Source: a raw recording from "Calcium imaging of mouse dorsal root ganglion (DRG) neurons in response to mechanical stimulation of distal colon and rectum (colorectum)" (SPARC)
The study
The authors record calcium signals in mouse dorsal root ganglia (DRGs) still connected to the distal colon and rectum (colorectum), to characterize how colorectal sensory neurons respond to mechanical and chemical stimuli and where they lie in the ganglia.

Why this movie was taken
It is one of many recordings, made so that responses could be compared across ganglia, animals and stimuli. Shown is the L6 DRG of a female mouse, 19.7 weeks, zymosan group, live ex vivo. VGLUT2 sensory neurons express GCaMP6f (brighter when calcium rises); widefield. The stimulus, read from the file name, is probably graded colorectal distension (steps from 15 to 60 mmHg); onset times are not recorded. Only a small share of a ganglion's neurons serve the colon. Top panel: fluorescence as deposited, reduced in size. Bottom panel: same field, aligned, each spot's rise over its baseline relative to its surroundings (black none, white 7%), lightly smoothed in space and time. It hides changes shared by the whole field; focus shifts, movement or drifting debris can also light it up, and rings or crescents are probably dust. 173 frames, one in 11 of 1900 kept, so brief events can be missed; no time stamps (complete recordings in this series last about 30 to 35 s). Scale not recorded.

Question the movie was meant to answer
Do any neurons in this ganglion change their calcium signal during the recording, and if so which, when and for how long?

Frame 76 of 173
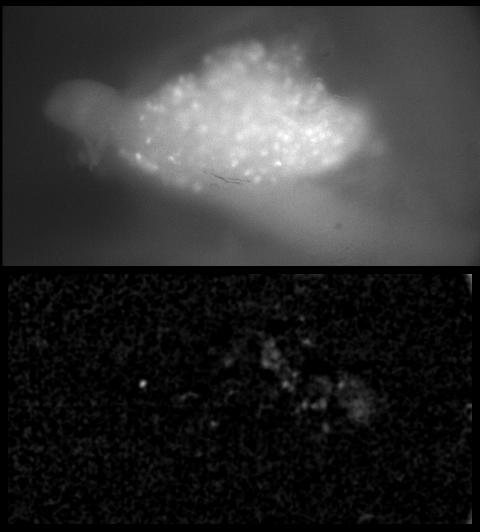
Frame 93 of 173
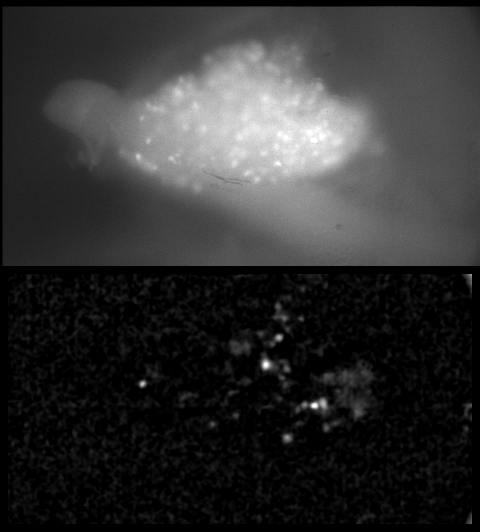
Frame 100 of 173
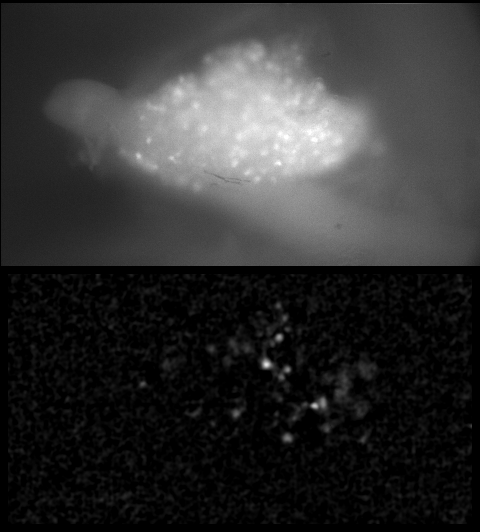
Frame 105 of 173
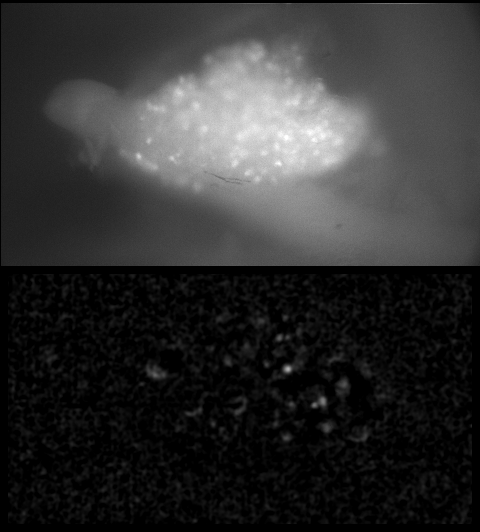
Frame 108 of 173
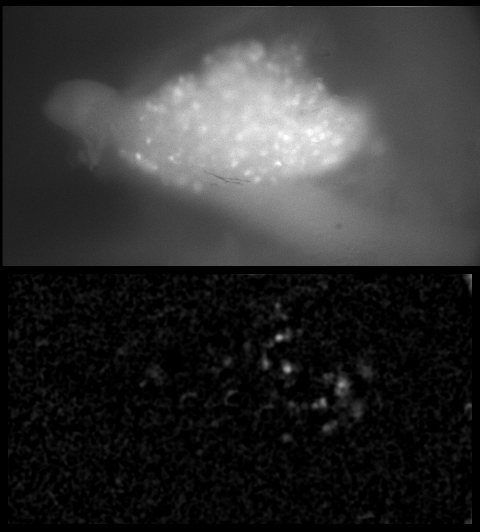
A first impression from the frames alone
Growing peaks may partly be calcium piling up rather than stronger drive. The peaks rise step by step, but the level from which each step starts rises too. By the values in my notes, the mid-ganglion soma starts step 3 from about 4% and reaches nearly 14%, then starts step 4 from about 7% and reaches about 16%. Its increment is therefore about 10% and then 9%, not larger. The lobe-base soma goes from under 2% to 10%, then from 6% to 12%. The tapered pair behaves differently: it had fallen to about 3% before step 4 and then gains about 9 to 10%. So pressure coding in the first two cells may be overstated by summation or indicator saturation, while the tapered pair may truly grow. This qualifies the summary's reading of an ordered increase as pressure coding. Gaps of only about 2 s (assuming a 30 to 35 s recording) are short for full clearance.

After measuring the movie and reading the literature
Leftover calcium does not raise one neuron's peaks
In one sensory neuron, seen in two recordings, the calcium glow does not fade fully between pressure steps, yet the last step is no brighter for starting higher; why it levels off was not tested.

What cannot be tested comes first: without spikes, recorded pressures, all frames or longer gaps, the reason a neuron levels off stays open.

When the gut is stretched in steps, some L6 neurons brighten at each one. The first reader noticed that two begin each step from a higher floor and warned that growing peaks might be leftover calcium.

The floors rise in both. With a step clock taken from motion-correction padding, the mid soma starts steps 2, 3 and 4 at 3.3, 6.2 and 10.5%, and the lobe-base soma at -1.5, 2.9 and 9.2%. Region size and reference ring do not change this. The peaks barely grow in the last step: 13.9 to 14.4% in the lobe soma, 17.1 to 18.3% in the mid soma, whose late level falls.

Can leftovers lift a peak? A simulation with equal drive and the movie's sampling shows floors rising while the last two seconds of step 4 gain at most 0.7%, because a five-second step outlasts the leftover. Rising floors are expected after a larger response, and subtracting them makes equal responses look smaller. Growth over steps 1-3 survives deconvolution.

The claim I keep is narrow: in the lobe soma, one cell in two of two runs, the late level is not made by carry-over. In Lyr2, floors of 4.3, 6.2 and 7.0% lead to about 10.5% each time. It is not a rule. Where the floor rose from step 3 to 4, the late level rose too in 1 of 7 spots in Lyr1 but 3 of 5 in Lyr2. In Lyr1, lobe floor and plateau did rise together from step 2 to 3. The mid-soma floor rise does not repeat in Lyr2. The tapered blobs are largely shared haze, and one of two grows again in Lyr2.

Why it levels is inferred. Flat plateaus alone also fit a linear cell with equal drive. A linear model does worse in 10 of 10 cell-runs, but drive in the gaps wins 7 and saturation 3, including cells that are not at issue. The tissue does not return fully to its starting position between steps, so some stretch may persist. A ceiling and/or continued drive is my best guess (0.65).

The laboratory already reported baseline summation in this preparation and prefers spikes to amplitude (PMC6513768; PMC7991386). What is left is a small, ordinary measurement across pressure steps in one ganglion of one mouse, with stimulus inferred from the file name.

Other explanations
- Linear pile-up inflating peaks (the reader's). For: floors rise; summation above 0.5 Hz is documented in this preparation. Against: simulation gives at most 0.7% at the end of step 4, and lobe plateaus do not follow floors. 0.1 as the main cause.
- Plain linear calcium with equal drive at steps 3 and 4. For: reproduces rising floors and flat plateaus. Against: lobe half-rise 0.4 s but slow decay, fraction left 0.50 then 0.65; simulated floor 6.7 at tau 2.5 s against 9.2 seen. 0.15.
- Indicator saturation. For: best BIC for lobe Lyr1 and mid Lyr2. Against: gap drive better for lobe Lyr2 and mid Lyr1; lobe near 5% about 5 s after the last step in Lyr2.
- Continued firing or residual gut stretch in gaps. For: late persistence; padding does not return to its start (Lyr1 1.8, then 2.7-3.4 px in gaps; Lyr2 0.7, then 1.6-2.5). Against: padding is alike in Lyr1 gaps 2 and 3 while the lobe floor goes from 2.9 to 9.2; the soma at (39,278) falls to 0.04-0.18 in those gaps. These last two rivals share 0.65 and cannot be separated.
- Motion, focus, haze. 0.05 for the two somata (rings, radii, sharpness); large for the tapered blobs.
- Overlap in the mid ROI with a neighbour about 7 px away: not excluded.

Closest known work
- PMC6513768 (opened), the nearest. Same preparation, indicator and 5-s pressure steps. Fluorescence returns in 1-2 s; summation with rising baseline starts above 0.5 Hz; above 4 Hz intensity can still be a proxy for rate; magnitude is less robust across cells than spikes. Left as new: only the per-cell floors and plateaus across pressure steps in one ganglion.
- PMC7991386 (opened). Baseline rise shown with electrical stimulation, not between pressure steps.
- PMC8060029 (searched inside; no match for saturat, supralinear, nonlinear). Cortex; not used.
- PMC6709205 (not opened). GCaMP6s transients in parvalbumin DRG neurons.
- PMC3791392, PMC4220011 (not opened). Colonic stretch afferents.

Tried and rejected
Bottom-panel amplitudes rejected: clipped at 7%. First registration failed on a library argument, rerun. A background patch with square steps was traced to padding and used as the clock. Single-exponential decays gave inconsistent times, so three models were compared; their winner is mixed and not specific. (139,314) dropped for clipping. The first survey output was cut off and redone with counts; a general 'plateaus ignore floors' rule was dropped because Lyr2 gave 3 of 5 against. The earlier argument that flat plateaus rule out linear calcium was dropped after the simulation. Full-frame deconvolution and longer or shuffled gaps cannot be run.

PROJECTION, AVERAGING, EXCERPTING. Measurements use the resized, 8-bit, motion-corrected top panel, not the smoothed bottom one. Sampling 1 in 11 alone does not create floors: simulated floors at tau 0.4 s stay at or below 0.4. Widefield light from overlapping cells could add to the mid floor and does add to the tapered blobs. Brief spikes are lost, so continued firing cannot be seen.

